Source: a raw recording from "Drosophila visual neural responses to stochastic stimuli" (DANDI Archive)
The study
The authors alter ion channel expression in single cell types of the fly motion-detection circuit and ask how the timing of their signals bears on the speed tuning of the direction-selective T4 (light edges) and T5 (dark edges) cells. Mi1 is one of the excitatory inputs to T4.

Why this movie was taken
It is one recording of many, across manipulated and control flies, and was not chosen for what it shows. A living female Drosophila overexpresses the potassium channel slowpoke in Mi1. T4 and T5 in the optic lobe carry GCaMP6f (brighter when calcium rises), imaged by two-photon at 930 nm. Left: fluorescence, fixed contrast. Right: dF/F against each pixel's 25th percentile in the clip, -75.9% (black) to +412.2% (white). The session included random gratings; what was shown in this clip, and when, is not stored. It covers 0 to 59.69 s, the first 780 of 12762 raw frames, 4 averaged per frame (about 0.31 s, taking 13 Hz as the true rate), 1 px smoothing, enlarged 2x. Frames appear already motion-corrected; 225 raw frames were moved back, so black margins and jumps can occur. Horizontal stripes or uniform flicker are probably stray stimulus light. No scale; orientation uncertain.

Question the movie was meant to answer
Does T4/T5 calcium fluorescence change during the clip and, if so, where and when?

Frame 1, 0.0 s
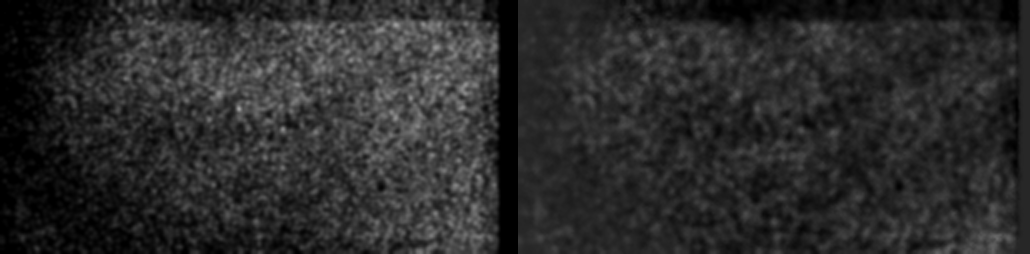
T4 and T5 are the first direction-selective neurons in the fly's ON and OFF motion pathways. From other work, T4 dendrites in the medulla combine excitation from Mi1 and Tm3 with differently timed inputs from neighbouring columns, while T5 does the equivalent in the lobula with Tm cells. Both send axons to four lobula plate layers, each tuned to one of four directions. Because direction is computed from relative timing, changing how fast Mi1 depolarizes and recovers could shift T4's speed tuning. Slowpoke, a calcium- and voltage-gated potassium channel, would probably hasten Mi1 repolarization when overexpressed; T5, which does not depend on Mi1 as a main input, is a useful comparison. GCaMP6f here reports calcium in T4/T5, not in Mi1 itself.

At the start, the T4/T5 neurites appear to be near resting calcium. The reporter gives a dim, diffuse signal across the neuropil, fading toward one side where labelled processes are probably sparse or out of the focal plane. Their dF/F lies close to, or modestly above, each pixel's low baseline, without a distinct active layer or cluster of terminals. The fine speckle, also evident in the close-up, is mostly photon noise rather than individual boutons, so layers and cell type cannot yet be assigned.

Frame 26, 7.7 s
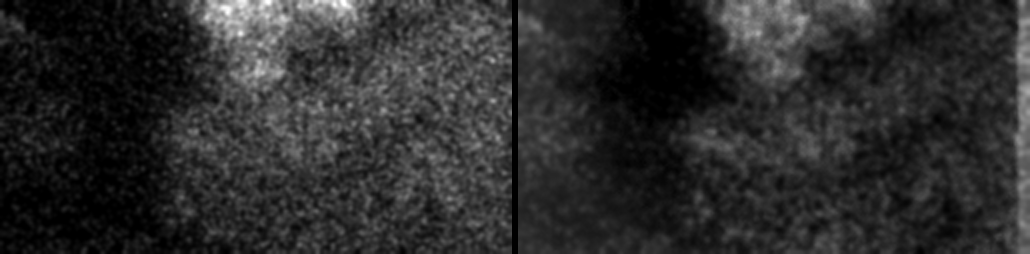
The fly's brain is probably moving under the objective, so the imaging plane cuts through different parts of the T4/T5 arbor. Faint curved bands come and go between 1.2 and 5.2 s. By 6.5 s a bright labelled region with a dark gap beneath it lies at one edge of the field, and at 7.7 s it is a lobed mass beside a nearly unlabelled area. Calcium influx can brighten terminals within a fraction of a second, but it would not redraw neuropil borders or empty neighbouring tissue of label. The shifting black margins also indicate large displacements. Contractions of head muscles, proboscis or gut are plausible causes.

The bright mass may be more densely labelled T4/T5 neuropil, perhaps with some added calcium, but its layer and cell type remain uncertain. Its raised dF/F compares different tissue at the same pixels, so it cannot be read as a visual response. For the same reason, my earlier reading of near-resting calcium was too confident.

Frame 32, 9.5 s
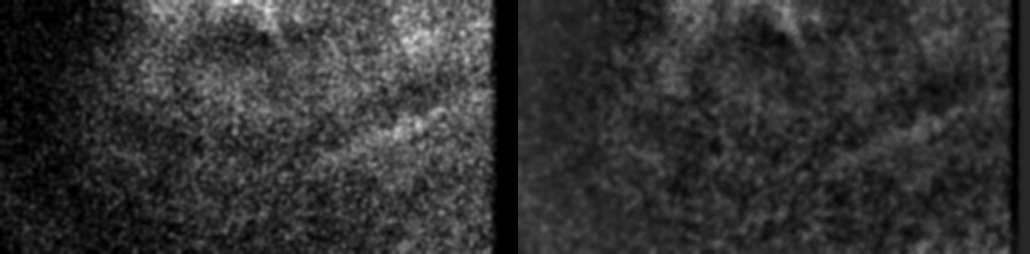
The brain is still moving, and the imaging plane seems to pass into a different, layered part of the T4/T5 arbor. At 8.3 s the dense neuropil brightens as a broad strip along the field edge, but most of it is gone by 8.6 s, as the registration margin begins to shift. GCaMP6f signals usually fade over several hundred milliseconds, so such an abrupt loss fits tissue leaving the view better than calcium being cleared. The empty area beside the mass also fills with weak label, which calcium alone would not readily explain.

From 8.9 s a slanted boundary emerges, and by 9.2 to 9.5 s labelled neurites form a narrow band alongside a darker strip. This is probably a layer of T4/T5 processes, perhaps one lobula plate layer, though medulla or lobula layers are possible. The band's modest dF/F rise could include activity, but it appears with the new anatomy, so no visual response can be assigned.

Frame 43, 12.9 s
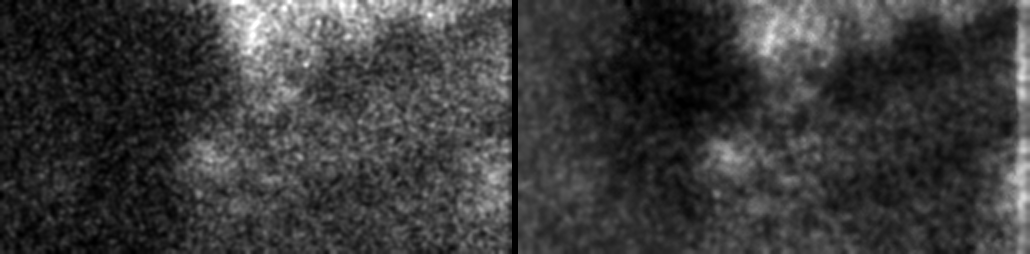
T4/T5 processes probably answer a visual stimulus here, giving the first credible calcium signals in this clip. From 9.8 to 10.2 s one short stretch of the slanted band brightens sharply, while the rest of the band and the dense neuropil at the field edge stay nearly in place. By 10.8 s that stretch is dim again but still visible, a decay compatible with GCaMP6f. Several other flies recorded the same way, including one whose brain barely moves, also brighten locally at about 10 s, as a shared stimulus would produce.

A second patch then appears beside the weakly labelled side at 10.8 to 11.1 s and lies farther along the arbor in each later frame, below the middle of the field by 11.7 s and near the far side by 12.6 to 12.9 s. The brain moves again from 11.7 s, the band disappears and by 12.9 s a lobed mass resembling that at 7.7 s is back, but the patch travels much farther than the mass shifts. Patches cross the other flies' arbors in the same direction at the same time, so an edge is probably exciting neighbouring retinotopic columns in turn. The changing plane still makes its brightness and exact path here uncertain.

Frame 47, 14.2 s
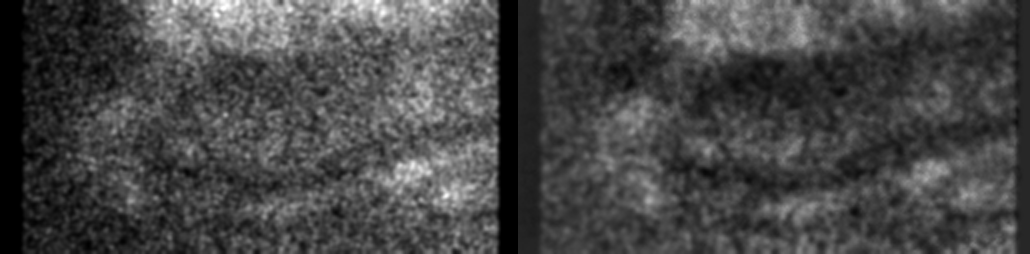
The brain is still shifting, and the T4/T5 arbor is sliding back toward a layered plane. From 12.9 to 13.5 s the dense neuropil mass and a small patch beside the sparsely labelled side move the same way, and the patch stays visible throughout. Joint movement fits a labelled structure, perhaps a clump of processes, carried by the tissue. It lies elsewhere from the patch that had already crossed the arbor, so it does not count against that signal.

Near the far side, diffuse T4/T5 processes are bright from 12.9 to 13.5 s. At 13.8 s the neuropil between is nearly featureless, but by 14.2 s curved strips of labelled neurites separated by darker gaps have emerged, probably the same kind of layering seen around 9 to 10 s. Two short stretches of the lowest band are brightest, on the same far side. They may be the last columns excited by the passing edge, because in steadier recordings of other flies the travelling patch reaches that side at about 14 s. They also brighten as the band enters view, so labelling density or focus could contribute. The narrow dF/F rim at the very margin is a registration effect, although the fluorescence just inside it is real.

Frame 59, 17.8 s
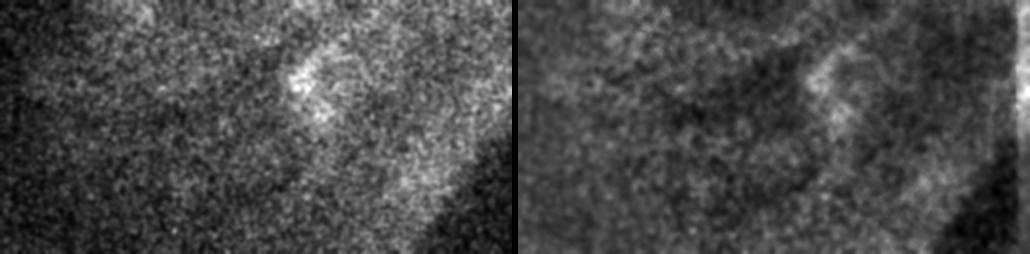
A short stretch of T4/T5 processes brightens slightly at 15.4 s, during the steadiest plane so far. From 14.8 to 17.2 s the dense neuropil at the field edge and the slanted band keep nearly the same layout. Within that band, one stretch stands out at 15.4 s, has largely blended back by 16.0 s and leaves only the faint band by 16.6 s. The fade suits GCaMP6f after a brief influx, but other flies recorded the same way show no shared response at this moment, so spontaneous activity or a small focus shift is likelier than a stimulus. The rest of the band stays near baseline, so no layer-wide response is visible. Unlabelled tissue is now brighter than before 10 s too, so the general rise is probably stray screen light rather than calcium.

By 17.8 s the brain has moved again: the dense mass is mostly gone, an unlabelled corner opens and the band is replaced by a broad oblique border. The bright hook of neurites with raised dF/F arrives with this new anatomy, so it may be dense label, active terminals or both.

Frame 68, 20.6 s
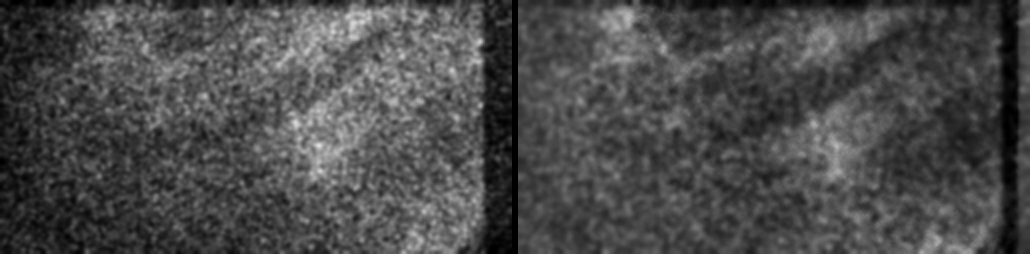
A compact clump of T4/T5 processes stays bright for about 2.5 s while the brain rocks slightly, so most of its flicker probably comes from focus. It is a hook at 17.8 s, a short pair of bright spots at 18.5 to 18.8 s, two dim lobes at 19.1 s, a bright hook again at 19.7 s and a pair at 20.3 s. These forms track the nearby unlabelled corner: the pair appears when the corner is small, the hook or lobes when it is larger. Repeated calcium influx into neighbouring terminals could add to this, but would not by itself explain that match. The clump's persistence favours dense label, sustained calcium, or both.

By 20.6 s a larger displacement fills the corner with labelled tissue and brings back slanted strips split by a dark gap. Only a diffuse patch remains near the clump, a loss that coincides with the new plane and so cannot be read as calcium decay.

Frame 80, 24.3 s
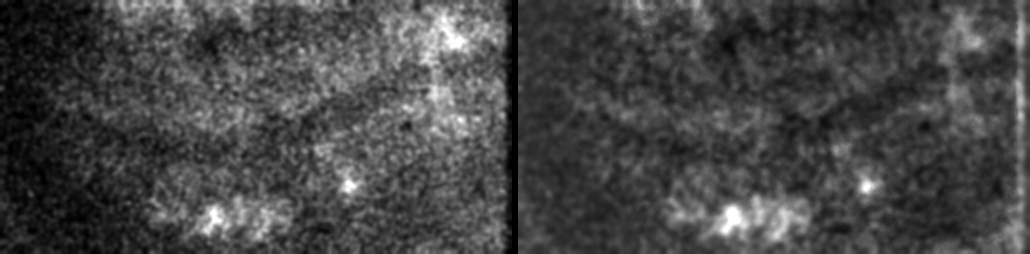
The clump of T4/T5 processes is probably a lasting, densely labelled structure that the rocking brain carries in and out of focus. After its diffuse stage at 20.6 s it is compact at 21.2 s, hooked at 21.8 s, blurred at 22.5 s and hooked again by 23.1 s. A slanted strand of labelled neurites now runs from the hook along a dark gap, so the clump probably sits at the margin of a layer. Repeated return to one shape favours anatomy, although it does not exclude some raised calcium.

A different signal then enters beside the weakly labelled side, probably calcium in successive columns of one layer. It is faint at 23.4 s, a compact patch at 23.7 s, and a row of bright lobes farther along by 24.0 to 24.3 s. The dark gap shifts far less than this patch advances, so displacement alone does not explain it. In other flies recorded the same way a patch begins to cross in the same direction at the same time, which points to a shared moving stimulus. The small spot near the former hook and the branched patch beyond the gap at 24.3 s do not clearly belong to it, and may be newly exposed label, calcium influx or both.

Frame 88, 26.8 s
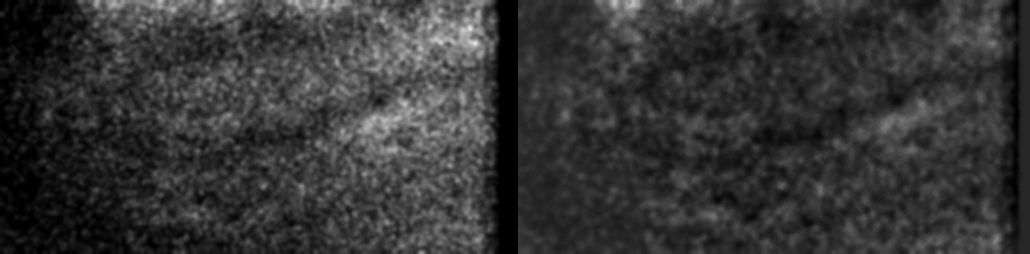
A patch of raised calcium probably crosses the retinotopic columns of one T4/T5 layer, as an edge moving past the eye would produce. The bright lobes continue away from the weakly labelled side at every step: the brightest dF/F lies farther along the row at 24.6 s, becomes a beaded line beside the dark gap by 25.2 s, and is a weaker patch near the far side by 25.8 to 26.2 s. Columns left behind dim within a frame or two, as GCaMP6f would after a brief influx.

Since 23.4 s the patch has covered most of the field at roughly 0.3 field widths per second, while the gap has shifted by less than a tenth of the field, so a sliding plane is a poor explanation. Other flies recorded the same way, with different brain movements, show a patch crossing in this direction at the same time. The active processes lie in a layer set back from the gap's thin border, so that border is probably part of a different layer. By 26.5 to 26.8 s the margins jump and only a faint streak remains along the gap.

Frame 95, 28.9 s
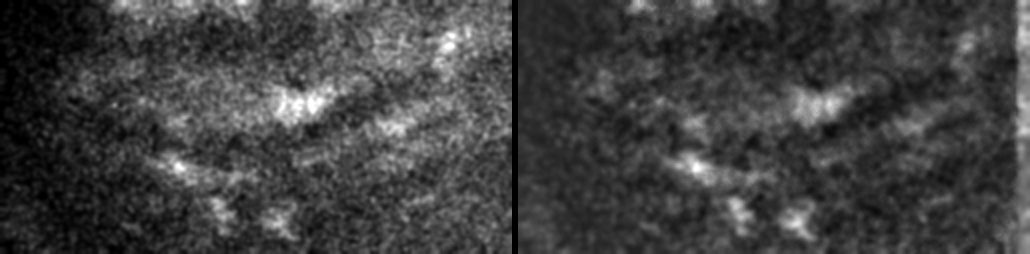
Small groups of T4/T5 processes probably take up calcium here, with better support than in most earlier episodes because the dark gap and the dense neuropil at the field edge stay recognizable throughout. First, one stretch of the streak along the gap sharpens at 27.4 to 27.7 s, with a spot near the weakly labelled side, then softens by 28.3 s as the margin shifts.

Another patch, on the weakly labelled side, then builds nearly in place: faint at 28.3 s, a short beaded line at 28.6 s and still bright at 28.9 s. By then a strong cluster lies on the opposite side of the gap from the streak, and two small patches lie deeper in the darker neuropil. Scattered growth over about 0.6 s suits GCaMP6f in several retinotopic columns, perhaps in more than one layer. The surrounding strips also become crisper, however, so a focus shift may expose dense label. Persistence or decay in this same plane would be the next test.

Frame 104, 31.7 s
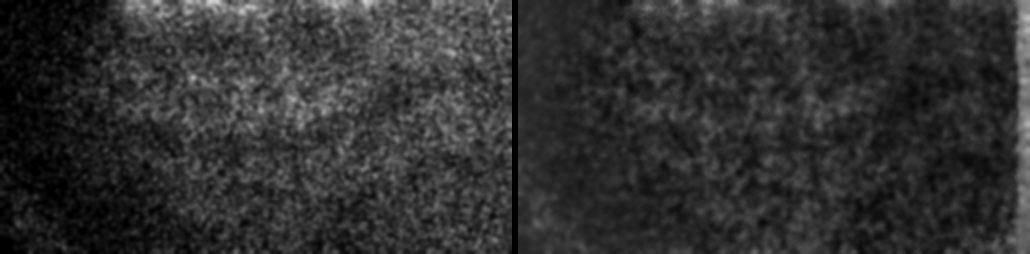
T4/T5 processes here give good evidence for brief local calcium signals that do not travel, because the patches mostly rise and fade while the dark gap stays recognizable. The patch deepest in the darker neuropil peaks at 29.5 s as the one near the weakly labelled side dims, so uniform stray light or a uniform brightness change cannot explain both. The deep patch then fades nearly in place through 29.8 and 30.2 s and is almost gone by 30.8 s. The cluster beside the gap weakens more gradually, leaving only faint spots by 31.4 s although the gap is still clear.

Staggered loss over 1 to 2 s is compatible with GCaMP6f after activity in separate columns, perhaps with repeated influx in the cluster. It passes most of the test I set at 28.9 s, since the layered plane hardly changes, though a slight tilt in focus could still contribute. Other flies recorded the same way are mostly quiet at this time, so these signals are less likely than the earlier crossing patch to follow a shared stimulus. At 31.7 s the gap itself blurs while the dense neuropil at the field edge remains, so the low, uniform dF/F then partly reflects a new plane and cannot be read simply as quiet neurons.

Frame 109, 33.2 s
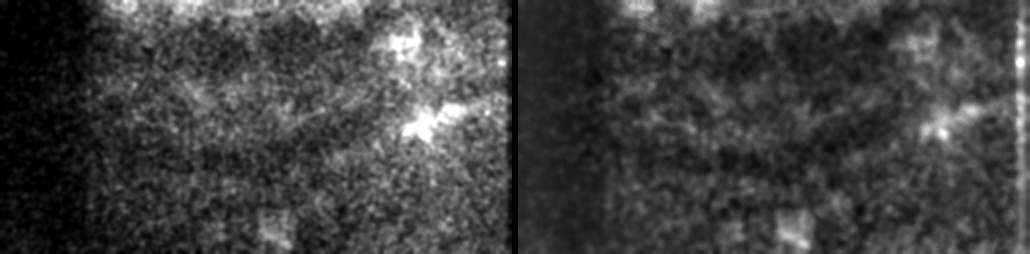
Small groups of T4/T5 processes take up calcium again, this time in a layer already seen dim. At 32.0 s the plane is still shifting, but by 32.3 s the dark gap and its thin labelled border are crisp with no bright stretch. That border should have stood out then if dense label alone made it bright.

At 32.9 s the border brightens at its end far from the weakly labelled side. By 33.2 s the peak is stronger and lies nearer that side, a patch has appeared across the gap, and another deeper in the neuropil has grown. The gap and the dense neuropil at the field edge hold almost perfectly still, so a rigid slide does not explain the moving peak.

Successive activation of neighbouring retinotopic columns by an edge would fit, this time coming from the opposite end to the patch at 23.4 to 26.2 s. Other flies recorded the same way light up at the same end at the same time, which favours a shared stimulus over spontaneous activity, although two frames here give only the start of the course.

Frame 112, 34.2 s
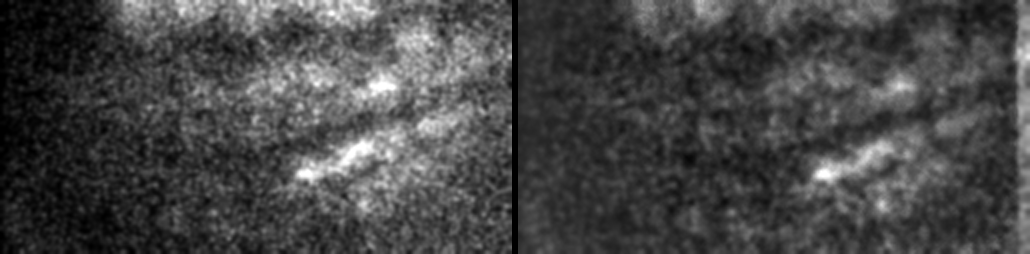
Calcium in the border layer keeps progressing toward the weakly labelled side, though unevenly, while separate groups of T4/T5 processes flare elsewhere. The bright stretch of the gap's border softens by 33.5 s and stays modest near the same place at 33.8 s, then at 34.2 s a new stretch lights up farther along. Across the gap, a patch flares at 33.8 s, somewhat nearer the weakly labelled side than before, and is weaker at 34.2 s. Deeper in the neuropil, a weaker signal goes the other way, away from the weakly labelled side: it stretches, shrinks to a compact spot and is then largely lost.

The gap and dense neuropil stay almost fixed, so rigid drift cannot produce these changes. An edge exciting successive columns is the simplest reading of the border, because in other flies recorded the same way a patch is part-way across in this direction at the same time. The dim phase may mean that cells in those columns respond weakly or lie outside the focal plane. The deep signal's opposite course does not fit the same edge acting on one shared map, and may be separate local activity; its movement weakens my use of it at 33.2 s as a steady landmark.

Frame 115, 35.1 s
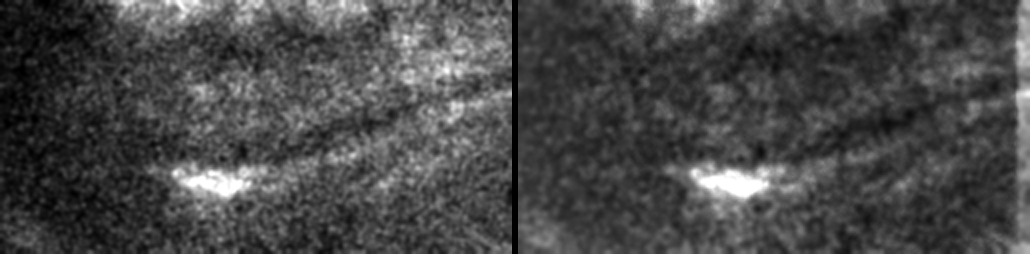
A patch of raised calcium travels along one T4/T5 layer, almost certainly a response to a moving edge. The bright stretch on the gap's border advances toward the weakly labelled side at every step from 34.2 to 35.1 s, becoming most intense at 34.8 s, when its core reaches the top of the dF/F scale. The dense neuropil and the gap shift by no more than about 1% of the field meanwhile, so rigid drift does not explain the advance. Retinotopic columns activated in succession would look like this, with calcium falling behind the leading columns, at roughly a quarter of the field width per second over the whole sweep since 32.9 s.

Patches cross the other flies' arbors in the same direction at the same time, so the sweep follows a shared stimulus rather than this fly's brain movement. The patch that crossed at 23.4 to 26.2 s ran the other way and in a layer set farther back from the gap. Neighbouring layers preferring opposite directions would explain this; from other work, T4 and T5 axons sort into lobula plate layers that way (PMC5582866). Signals across the gap and the patch beyond the border, briefly clear at 34.5 s, do not follow the same course, so some activity is independent of the sweep.

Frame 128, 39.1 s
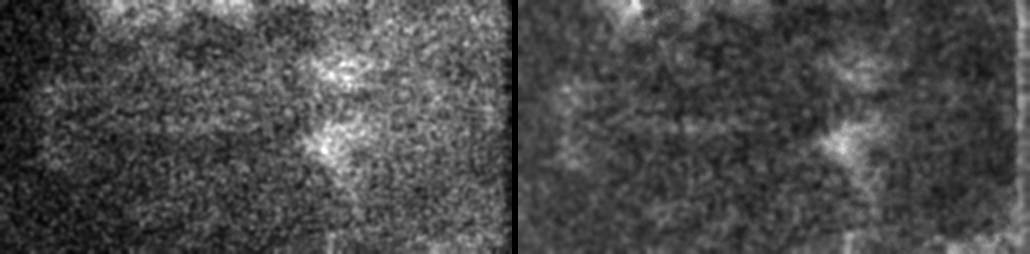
The travelling calcium patch completes its course, and the T4/T5 layer that carried it returns close to baseline. At 35.4 s it is a narrower arc still nearer the weakly labelled side, by 35.7 s a faint arc reaching farther that way, and by 36.3 s it is barely distinguishable. The gap and dense neuropil hold nearly still throughout, so the loss is probably calcium clearing after the edge has passed, compatible with GCaMP6f, rather than a focus shift.

Another group of processes, beyond the border and farther from the weakly labelled side, probably has its own calcium transient. Its patch is faint at 35.7 s, strongest at 36.9 s and weak by 37.8 to 38.5 s, staying nearly in place while the gap and dense neuropil remain recognizable. This is good evidence for local activity, though its cause is unknown.

At 39.1 s the gap disappears as two bright patches emerge. They may be active terminals, but the plane has changed, so calcium cannot be separated from newly exposed label.

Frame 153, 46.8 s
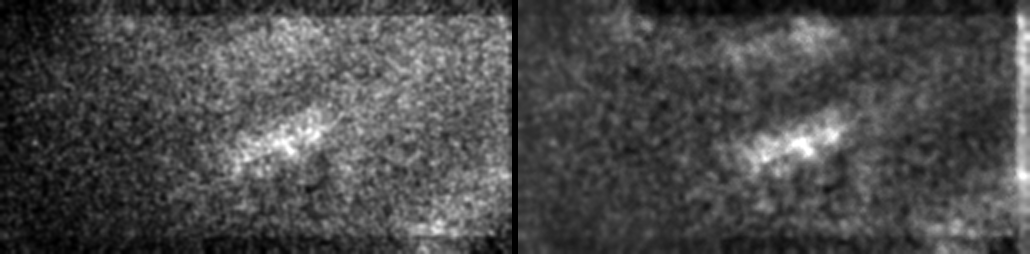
Two groups of T4/T5 processes on opposite sides of the dark gap stay bright for about 4 s, probably part dense label and part calcium. The pair seen at 39.1 s is still there at 40.3 s, when the gap reappears between them, and again at 41.5 and 43.1 s, so it was not merely exposed by the brief plane change. One member takes the hooked shape of the clump seen at 17.8 to 23 s when the plane shifts at 42.2 and 45.2 s, which favours a lasting structure. Between 43.1 and 44.3 s, however, the layered plane changes little, yet one patch is nearly lost and the other is only a faint spot on the border, which favours a real calcium component. The border spot brightens again by 45.2 to 45.5 s.

A new signal then sweeps the border layer. At 46.2 s the gap is crisp and a long stretch of its border has lit up; at 46.5 s the stretch is more intense, and by 46.8 s it lies nearer the weakly labelled side, with a broader patch across the gap. The tissue shifts far less than this stretch advances. Neighbouring columns are probably excited in turn, as at 34.8 s, and other flies recorded the same way show a patch moving in the same direction at the same time.

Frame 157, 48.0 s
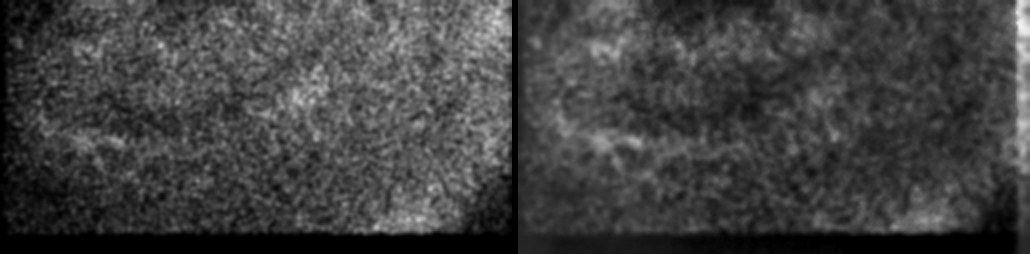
Calcium travels along two T4/T5 layers together, as an edge crossing successive retinotopic columns would produce. From 46.8 to 47.7 s the bright stretch of the gap's border advances toward the weakly labelled side, leaving a dimmer trail, and the patch across the gap advances the same way. A fainter stretch farther back on the border stays nearly in place, so rigid drift cannot explain the advance. Other flies recorded the same way show a patch crossing in this direction at this moment, which makes a shared moving stimulus the likely cause.

The border carried its patch the same way, in the same layer, at 32.9 to 35.7 s, when signals across the gap kept pace only briefly. The patch at 23.4 to 26.2 s ran the opposite way in a layer set farther back. The border layer has thus responded twice to one direction, suggesting that its cells prefer it. Matched movement across the gap suggests processes viewing similar parts of space. The margins jump at 47.1 s, so a tilting focus may contribute to the brightness. By 48.0 s the leading patches dim near the weakly labelled side as the gap blurs and an unlabelled corner opens, so that loss mixes the end of the sweep with displacement.

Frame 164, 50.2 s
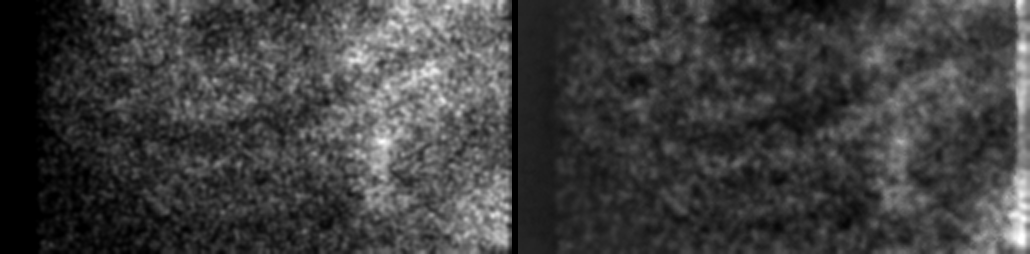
The brain is displaced strongly again, so the imaging plane leaves the layers that carried the paired patches, and most change here is probably anatomical. The bright stretch of the border, which had already reached the weakly labelled side, is lost by 48.3 s; in other flies recorded the same way the crossing patch also ends at about 48 s, but here the plane changes in the same frames. A compact spot sharpens in mid-neuropil. By 48.6 s that spot is intense and continues into a slanted strand of T4/T5 processes, beside an unlabelled corner. This resembles the clump and strand seen at about 22 to 23 s, so the tissue has probably returned to a similar depth, which supports dense label. Added calcium remains possible.

By 49.2 s the spot and strand have blurred into diffuse neuropil. A broad lobe follows at 49.5 s, and a bent band by 50.2 s, while the unlabelled corner enlarges and then fills with labelled tissue. The band's dF/F rises only modestly, so its fluorescence probably reflects mostly newly exposed processes. No visual response can be assigned.

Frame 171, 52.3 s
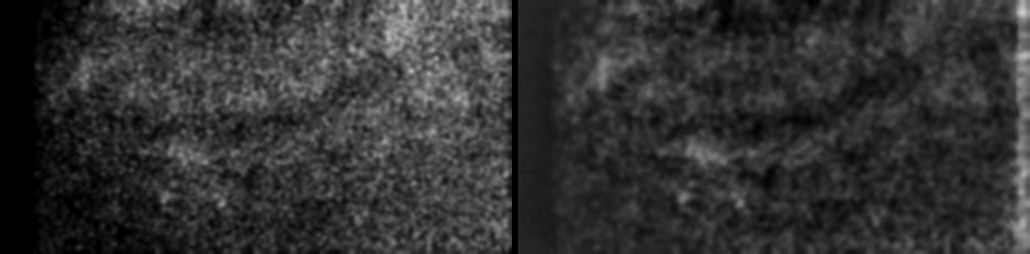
The T4/T5 arbor settles back into its layered plane, and only small groups of processes then show possible calcium signals. The bent band fades by 50.5 s, and from 50.8 to 51.1 s the dark gap and its thin labelled border become crisp as the margins change, so the border's reappearance is mostly anatomical. Its dF/F stays modest, which fits neurites near baseline when no strong patch occupies them.

By 52.0 s the border is a nearly continuous line, slightly brighter toward the weakly labelled side. At 52.3 s that stretch strengthens nearly in place while the far part blurs, so local calcium influx is plausible, but a tilt in focus could contribute. The peak does not advance steadily as it did at 46.8 to 47.7 s. Two small spots appear deeper, near a faint patch seen at 50.8 to 51.1 s; they may be terminals active again or dense label refocused. Another patch near the weakly labelled side shifts between 51.7 and 52.0 s, so its cause is unclear.

